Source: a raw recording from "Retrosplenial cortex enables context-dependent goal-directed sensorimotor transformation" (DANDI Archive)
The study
Thirsty head-fixed mice learn to lick for water within 1 s of a 3 ms single-whisker deflection, but only during one of two background noises; licking after a 10 ms tone is always rewarded. The authors ask how context changes the flow of cortical activity from sensation to movement.

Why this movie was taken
It is one of many control recordings, not chosen for its content. The marker is tdTomato (inferred; the file says jRGECO1a), calcium-insensitive, so changes reflect blood, movement or stray light. The mouse probably lacks ChR2. One widefield panel shows left dorsal cortex through the skull: anterior right, lateral up, midline along the bottom; the top right corner is outside the brain. Grey scale is dF/F, -1.6% (black) to +6.3% (white), without haemodynamic or motion correction. Four 5 s trials are joined, so the picture jumps at 5, 10 and 15 s; 0.1 s per frame, 27.8 µm raw pixels, enlarged 2x. Pink noise (whisker rewarded). Whisker at 1, 6 and 16 s, tone at 11 s; first licks ~1.6, 6.8 and 11.4 s, with water; none in response at 16 s. Blue laser for 1 s from each stimulus: just off the left edge (1, 6 s), x 38%, y 60% (11 s), x 49%, y 46% (16 s).

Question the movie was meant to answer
Without a calcium signal, does brightness change around stimuli, laser or licking, and where and when?

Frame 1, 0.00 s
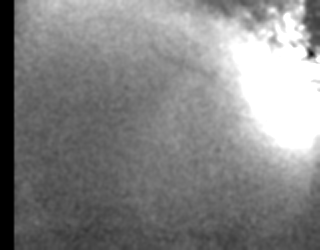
The left dorsal cortex of a head-fixed, thirsty mouse is seen here through the skull, from posterior visual areas through whisker somatosensory cortex to frontal motor and licking areas. From other work, a whisker deflection reaches barrel cortex through brainstem and thalamus within tens of milliseconds, then recruits whisker motor and frontal cortex before licking. Here the neurons are thought to carry tdTomato, which does not follow calcium, so spiking should not directly change its brightness. What remains is blood, whose haemoglobin absorbs excitation and emitted light as active tissue dilates its vessels over about a second, plus movement and stray light. The trials test how far these can mimic activity around whisker, tone, laser and licks.

The mouse is now 1 s before the first whisker stimulus, with no laser on. Central cortex sits about 2% above its reference, posteromedial cortex nearer 1% and the lateral margin nearer 4%; a faint oblique dark line is probably a surface vessel. The anterolateral edge already exceeds +6.3%, and the signal continues in speckles beyond the brain. That spill argues against a purely cortical source and favours stray light or moving tissue, perhaps from the face, though one frame cannot separate them.

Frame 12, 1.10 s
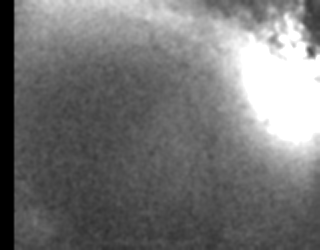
The cortex was already dimming before the whisker moved, probably because its blood volume was slowly rising and haemoglobin was absorbing more light. Central and medial areas lose about 0.8 percentage points between 0.2 and 1.0 s, while the posterolateral rim stays bright. Spontaneous dilation linked to arousal could do this, though a drift in head position or illumination could too.

By 0.1 s after the whisker deflection, barrel cortex shows no local brightening, to within about 0.1 point. That fits a calcium-insensitive marker, and vessels would hardly have begun to respond. The laser, parked beyond the posterior edge, produces no obvious flare; the posteromedial edge differs little from its level at rest.

The abrupt change is anterolateral: the saturated patch loses about a fifth of its area between 1.0 and 1.1 s, the vessel-like line blurs away, and the speckles outside the brain dim with it. Such a fast, joint change suggests a small movement, perhaps of the face or head in response to the stimulus, before the first lick at 1.6 s.

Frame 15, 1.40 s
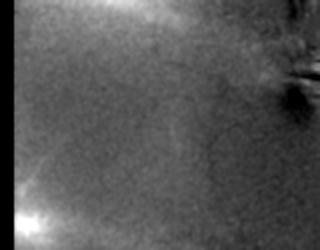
The mouse is probably moving its face, jaw or head in the run-up to the first lick at about 1.6 s. The anterolateral patch shrinks sharply by 1.2 s, further by 1.3 s, then by 1.4 s vanishes and partly falls below -1.6%. Much of it loses more than 6 percentage points in 0.1 s, far too fast for blood volume, and the speckles outside the brain fade in the same step, strengthening the case for movement or stray light. The posterolateral margin flashes brighter at 1.3 s, then falls too.

Posteromedial cortex meanwhile brightens progressively, saturating by 1.3 s and holding. Laser light could contribute, but its 1.0 s onset should produce a step unless the power ramps. The thin bright line nearby resembles a vessel edge exposed by a small shift of the brain, so movement, perhaps with blood shifting in large midline veins, is also plausible.

Barrel cortex still shows no distinct spot 0.4 s after the deflection; only broad, shallow change crosses the cortex, with posterior and medial areas slightly brighter and frontal areas darker.

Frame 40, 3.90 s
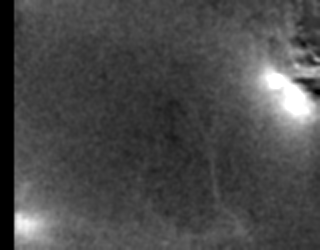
The mouse has begun licking and is probably drinking its reward, and fast movement seems to overlie a slower dimming. The fast part is probably jaw, face and head movement. The anterolateral edge rebounds by 1.8 s. By 2.1 s the lateral margin has fallen below -1.6%, and the darkness reaches frontal cortex by 2.6 s. The anterolateral edge flashes back at 3.0–3.1 s, is dark again from 3.2 to 3.6 s and partly saturates by 3.9 s. Blood volume cannot reverse that quickly, and the fine bright vessel-like lines in frontomedial cortex at 3.9 s suggest the brain has shifted.

Central cortex dims by about 2 percentage points between 1.9 and 3.6 s, which could be vessels dilating after licking and arousal. But the first 1.2 points go in 0.4 s, as the lateral margin darkens, and 1 point returns between 3.7 and 3.9 s, as the vessel-like lines appear. Movement or shading therefore probably shapes both the fall and the rebound.

The posteromedial patch outlasts the laser's end at 2.0 s and then flickers, nearly vanishing at 3.7 s and returning by 3.9 s. Neither direct laser light nor slow blood change is a likely main cause.

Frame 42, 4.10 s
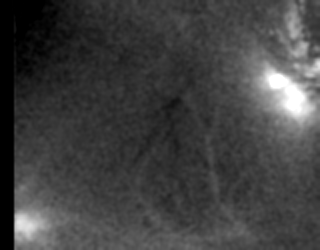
The mouse is probably still moving its jaw, face or head, perhaps while licking, and the cortex beneath appears to shift with it. The anterolateral patch swells well beyond its former border at 4.0 s and is back near its earlier size by 4.1 s, while the tissue outside the brain flares and fades in step. Mice typically lick at about 6–8 Hz, so 0.1 s frames would catch different phases of each cycle, but the tongue is not visible here.

By 4.1 s the far posterolateral cortex drops abruptly below -1.6%, too fast for blood volume; a head tilt or a moving ear or other tissue shading the light could do it. Surface vessels now show as a dark oblique branch in central cortex beside the persisting bright frontomedial line, a pattern that favours displacement over dilation.

Central cortex and the posteromedial patch change little while the edges swing, so the movement reaches them weakly at this moment, and no focal signal appears in barrel cortex.

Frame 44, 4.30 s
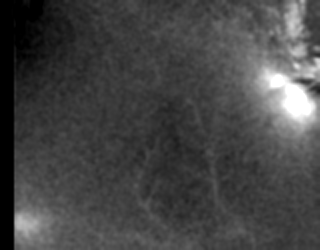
The mouse is probably in a rhythmic jaw or face movement, likely licking, and each stroke briefly changes the light over anterolateral cortex. The bright patch there drops from above +6.3% to below -1.6% at 4.2 s, then returns slightly larger by 4.3 s. Tissue beyond the brain flips with it. A swing of at least 8 percentage points each way within 0.2 s rules out blood volume as the main cause. It fits a repeated stroke, although sampling at 10 Hz cannot give the true lick rate.

The brain seems to shift as well: the dark oblique vessel branch in central cortex gains a bright neighbouring edge by 4.2 s and is mainly a bright line by 4.3 s. A vessel could hardly dilate and empty that fast. The dark posterolateral corner expands, then shrinks, probably from the same movement.

The central dimming, by contrast, largely persists, and the posteromedial patch is only weaker by 4.3 s. Barrel cortex again shows no focal brightening.

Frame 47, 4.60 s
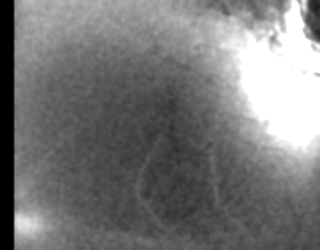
The mouse's face, jaw or head seems to be settling back toward the posture it held before the whisker stimulus. The anterolateral patch no longer flips: it enlarges at 4.4 s, holds at 4.5 s and by 4.6 s covers about 95% of the area it had at the start, merging with brightening tissue outside the brain. The posterolateral cortex, still near the bottom of the scale at 4.4 s, rises by about 4 percentage points by 4.6 s, mostly in the first 0.1 s. Almost the whole lateral rim therefore reverses its earlier darkening, too fast for draining blood but expected if tissue shifts in the light path.

The surface vessels suggest the brain itself is still displaced: the central branch becomes a continuous bright line by 4.5 s, while the lateral end of the frontomedial line fades. Central cortex, including the barrel region, rises only slightly and without a focus.

The posteromedial patch dips at 4.4 s and rebounds at 4.5 s, another sign that movement helps drive it.

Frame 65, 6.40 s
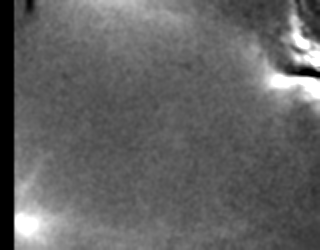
The mouse is now in its second trial, and 0.4 s after the whisker deflection it is probably already moving its face or jaw, ahead of the first lick near 6.8 s. Before the stimulus it seems to be at rest: the anterolateral patch keeps nearly one outline from 5.2 to 6.1 s, close to the one it settled into at the end of the first trial.

Medial cortex dims slowly between 5.5 and 6.0 s, before the deflection, as rising blood volume or drift could cause. That reverses by 6.3–6.4 s as the anterolateral patch collapses and the posteromedial patch appears with its thin vessel-like line. The same pairing followed the first deflection, so it is probably a repeatable pre-lick movement, too fast to be mainly blood. The posteromedial patch is absent at 6.1 s with the laser already on, which further weakens a direct laser explanation. Barrel cortex again shows no focus.

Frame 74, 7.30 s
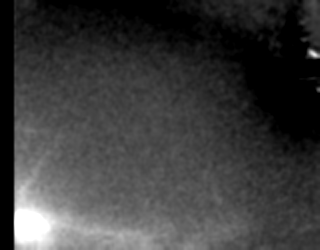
The mouse starts licking at about 6.8 s, and the cortex's edges seem to be driven by the same jaw, face or head movement as in the first trial. The anterolateral patch falls mostly below -1.6% at 6.5 s, 0.3 s before the first lick, partly rebounds at 6.6 s and collapses again at 6.7 s. It is bright again by 7.0 s and dark by 7.1 s, reversals too fast for blood volume. By 7.3 s the lateral margin has darkened too, about 0.5 s after the lick, close to the delay in trial one.

The posteromedial patch nearly triples in area by 6.5 s, with a bright streak along the midline, perhaps the edge of the sagittal sinus. It shrinks at 7.0 s as the anterolateral side brightens, then regrows as that side darkens. This opposition suggests a slight tilt of head or brain, and regrowth after the laser's end at 7.0 s argues against direct laser light.

Central cortex dims only slightly by 7.3 s, perhaps from early dilation or spreading shade. Barrel cortex shows no focus.

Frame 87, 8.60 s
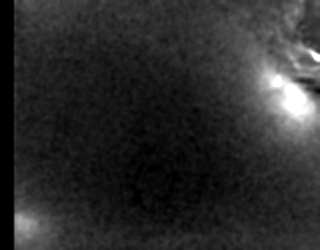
The cortex is probably filling with blood after licking and reward, as arousal and movement-related activity dilate its vessels and haemoglobin absorbs more of the tdTomato light, but movement seems to add to the fall. Central cortex loses about 2.6 percentage points between 7.1 and 8.5 s, reaching its low about 1.7 s after the first lick. The first half goes by 7.6 s while the lateral margin is dark, so shading may share in it. The rest fades more gradually while the margin brightens again from 8.0 s, which shade cannot explain and dilation can. The dimming is deepest in medial and frontal-central cortex and is not a distinct barrel-cortex spot, so it looks like a broad behavioural response more than a whisker-specific one.

The jaw or face probably keeps moving: the anterolateral edge partly recovers by 7.5 s, darkens again, brightens at 8.2 s, blackens at 8.3 s and saturates by 8.6 s, each time with the tissue beyond the brain. The posteromedial patch shrinks overall and is weak by 8.2 s, again opposite to the anterolateral side, consistent with a relaxing tilt.

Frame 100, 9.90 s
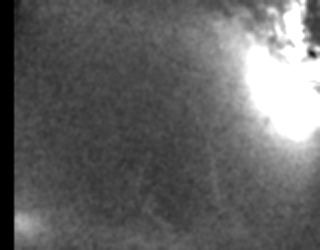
The cortex is probably clearing the extra blood it took up after licking, so haemoglobin absorbs less and the tdTomato signal rises. Central and medial cortex, including the barrel region, regain about 1.4–1.9 percentage points between 8.6 and 9.9 s, about 2 to 3 s after the first lick. Recovery in trial one began after a similar delay. The return is broad and has no barrel-cortex focus, but it is not smooth: about 0.7 point returns in the first 0.2 s as the anterolateral patch swells, and the centre slips back slightly at 9.4 s as that patch goes dark. Movement therefore adds to it.

The mouse probably makes two more jaw, face or head movements: the anterolateral patch swells until 9.0 s, collapses by 9.2 s, recovers slightly, collapses again at 9.4 s, then regrows to nearly its 9.0 s outline by 9.9 s. Posteromedial cortex saturates from 9.2 to 9.4 s, more than 2 s after the laser ended, again favouring tilt. Both brighten by 9.7 s, however, so simple opposition is incomplete. Fine bright frontomedial lines, probably vessel edges, suggest that the brain remains slightly displaced.

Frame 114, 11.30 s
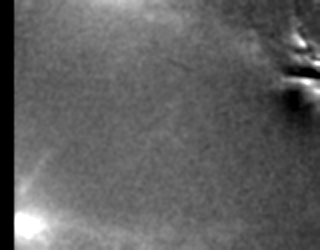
The mouse appears to be at rest in its third trial, then moves its jaw, face or head soon after the tone, before the first lick near 11.4 s. The anterolateral patch keeps its outline from 10.1 to 11.0 s, loses more than half its area by 11.1 s and by 11.3 s is nearly gone, partly below -1.6%. Across the three trials the collapse is reached 0.1–0.3 s before the first lick, but also 0.3–0.5 s after the stimulus, so these times alone cannot separate lick preparation from a reaction to the cue. The tone shows that whisker input is not needed. In another recording of this mouse, the edge collapsed 0.1 s after a tone although the first lick came 1 s later, which favours an early reaction.

The posteromedial patch and its thin vessel-like line return by 11.2 s, although the laser now targets central cortex, where no clear spot appears. That is the clearest evidence yet against direct laser light as the patch's cause and favours tilt or displacement.

Posteromedial cortex dims until about 10.6 s, possibly from slow vessel dilation. It starts recovering before the tone, then central and medial cortex rise by about 1 percentage point between 11.0 and 11.2 s. Movement probably causes this, since blood rarely clears so fast. No auditory focus is evident.

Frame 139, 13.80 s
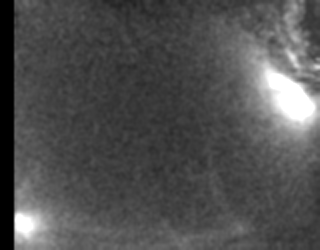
The cortex probably takes up some blood as the mouse licks for the tone reward, while jaw, face or head movement keeps disturbing both its edges and its centre. Central cortex loses roughly 1.5 percentage points between 11.7 and 12.6 s, but 0.9 of this goes between 12.0 and 12.2 s, just as the posteromedial patch shrinks from its largest extent, so much of the fall is probably movement. The centre jumps back by 0.6 point at 12.9 s, then drops to its lowest level at 13.5 s. By 13.8 s it remains about 1.2 points below its 11.3 s level, which would fit a slower blood component following licking even without a whisker stimulus.

The lateral margin darkens from 11.7 s and is well down by 12.1 s, 0.7 s after the lick, much as before. The anterolateral patch returns at 13.0 s, goes dark at 13.2 and 13.5 s and saturates by 13.8 s, too fast for blood. Posteromedial cortex often opposes it, but both are low at 12.6 s, so tilt alone is insufficient.

The laser's central target shows no clear spot at 11.7 s and no focal loss after its end at 12.0 s; anything weaker than about 0.1–0.2 point would be hidden by the movement.

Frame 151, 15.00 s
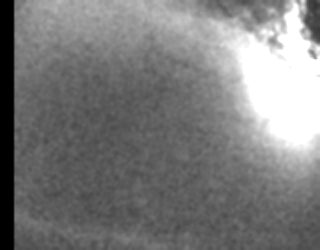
The cortex is probably clearing the blood it gained after licking, while the mouse settles back toward its resting posture. Central and medial cortex, including the barrel region, regain roughly 1 percentage point between 13.8 and 14.8 s, mostly by 14.4 s, with no focus. That is about 2.5–3 s after the first lick, close to the recovery in trial two, so this slow response again needs no whisker stimulus.

The anterolateral patch expands until about 14.2–14.4 s, then nearly holds its outline, suggesting jaw or face movement has eased. The brain has probably not fully returned: fine frontomedial vessel lines and the posteromedial patch, though weaker, persist to 14.8 s. Both patches are bright together, so simple tilt again falls short.

By 15.0 s the mouse is in its fourth trial, probably at rest before the whisker deflection: the posteromedial patch and frontomedial line are absent and the anterolateral patch is large. The brighter lateral rim reflects the join between trials, not a sudden response.

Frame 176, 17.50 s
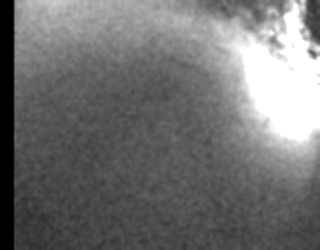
The mouse misses this whisker deflection and seems to stay still, so effects hidden by movement in the lick trials become visible. The anterolateral patch keeps roughly its outline from 15.0 to 17.5 s, and the posteromedial bright patch never appears. With whisker and laser both delivered but no lick, this supports movement as the source of the earlier fast changes. In a related whisker task, jaw and tongue moved before licking in hits but not in misses [PMC8285666].

A faint spot, about 0.25 percentage points above its surroundings and roughly 0.4–0.5 mm wide, appears within 0.2 mm of the laser target at 16.0 s, holds, and is gone by 17.1 s. It starts and stops with the laser far faster than vessels could, so it is probably direct or laser-excited light. Barrel cortex, about 0.5 mm away, shows no focus of its own.

Central cortex dims by about 0.8 points from 15.0 to 15.9 s, before the deflection, and posteromedial cortex by nearly 2 by 16.7 s, while the lateral margin brightens by about 0.9 between 15.9 and 17.5 s. Arousal-related dilation fits the dimming, but the opposite sign laterally fits a slow tilt or illumination change too. A ripple near 2 Hz, a few tenths of a point deep, probably follows breathing.

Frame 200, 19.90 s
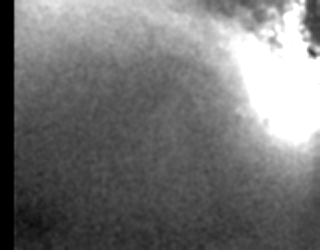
The mouse stays largely still after its miss, and two gentle changes remain. The first is rhythmic: central and posteromedial cortex rise and fall together about twice a second by a few tenths of a percentage point, with clear dips at 18.1, 18.6 and 19.6 s. Swings that reverse within 0.2–0.3 s are too quick for vessel dilation, so breathing, moving the brain slightly or changing venous filling, is the likely cause; no breathing record confirms it. The anterolateral patch swells by roughly a fifth at 18.3–18.5 s and again at 19.7–19.9 s, with the tissue beyond the brain, so these are small body or head movements, far weaker than around licking.

The second is slow: the lateral margin brightens by about 1 point between 17.6 and 19.5 s, while posteromedial cortex stays low and the centre is nearly level. Such opposite behaviour along the medial–lateral axis is hard to explain by one cortex-wide blood change and suggests a slow tilt or illumination shift, perhaps with local blood changes added. Barrel cortex and the former laser target show no delayed focus.

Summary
In this task, whisker or sound input is thought to pass through sensory cortex to motor areas that drive licking. The presumed tdTomato cannot report that spiking, so this movie shows mainly the body's side effects. At rest, the anterolateral edge is bright with a nearly stable outline (0.0, 5.2–6.1, 10.1–11.0 s). In all three lick trials it goes dark 0.1–0.3 s before the first lick (1.4, 6.5, 11.3 s), while posteromedial cortex brightens. Reversals at 4.1–4.3 s, with tissue beyond the brain changing in step, fit jaw, face or head movement. The lateral margin is dark by 0.5–0.7 s after the first lick (2.1–2.2, 7.3, 12.1 s). Central cortex then dims by about 1.5–2.6 percentage points over 1–2 s and recovers. Vessel dilation would produce that, but steps of about 1 point within 0.2 s (3.7–3.9, 12.0–12.2 s) show movement mixed in. In the miss trial the edge barely changes. Medial dimming, lateral brightening, a ripple near 2 Hz and a weak laser spot remain.

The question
Largely answered for this clip. Brightness does change without an expected calcium signal. The largest changes span at least 7.9 percentage points, the whole display range, along the anterolateral edge; together with posteromedial brightening they surround licking. Broad central dimming follows more slowly (lows at 3.6, 8.5 and 12.6–13.5 s). Barrel cortex shows no whisker focus at 1.0, 6.0 or 16.0 s, matching tdTomato mice in a related task [PMC8285666]. The laser does leave a trace: at its central target it adds about 0.25 points from 16.0 to 17.0 s, switching off by 17.1 s. At 11–12 s no clear spot emerges from the movement, and the off-edge laser gives no clear step. The miss argues that stimulus plus laser alone do not cause the fast changes. Still, it is one miss, every stimulus coincided with laser, and the marker is inferred. Without correction, blood and movement cannot be separated fully.

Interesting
1. The anterolateral edge changes before each detected first lick, but also 0.3–0.5 s after each cue. In another recording of this mouse it collapsed 0.1 s after a tone, 1 s before the lick, and also without any lick response. Jaw or face muscles probably react early, so such signals could mimic motor preparation. I am fairly confident of the timing, less of the source. High-speed face video or jaw-muscle recording, and shielding the edge from stray light, would test it.

2. Posteromedial cortex brightens beside vessel-like lines around licking, outlasting the laser (3.9, 7.3, 9.2 s). The brain may shift within the skull, or blood may leave large midline veins, perhaps through trunk-muscle bracing. Positive midline signals also occurred in other tdTomato mice [PMC8285666]. My confidence is moderate for displacement and low for bracing. Two-photon tracking of brain and skull with abdominal-muscle recording could separate these.

3. Central or medial cortex is lower just before the stimulus than at trial start in three of four trials (1, 2 and 4); in the tone trial it dips at 10.6 s and recovers. This could be arousal-related dilation, but chance, breathing or illumination drift remains possible, so my confidence is low. Green reflectance imaging with pupil and breathing records, averaged over many trials including unpredictable no-stimulus ones, would test it.

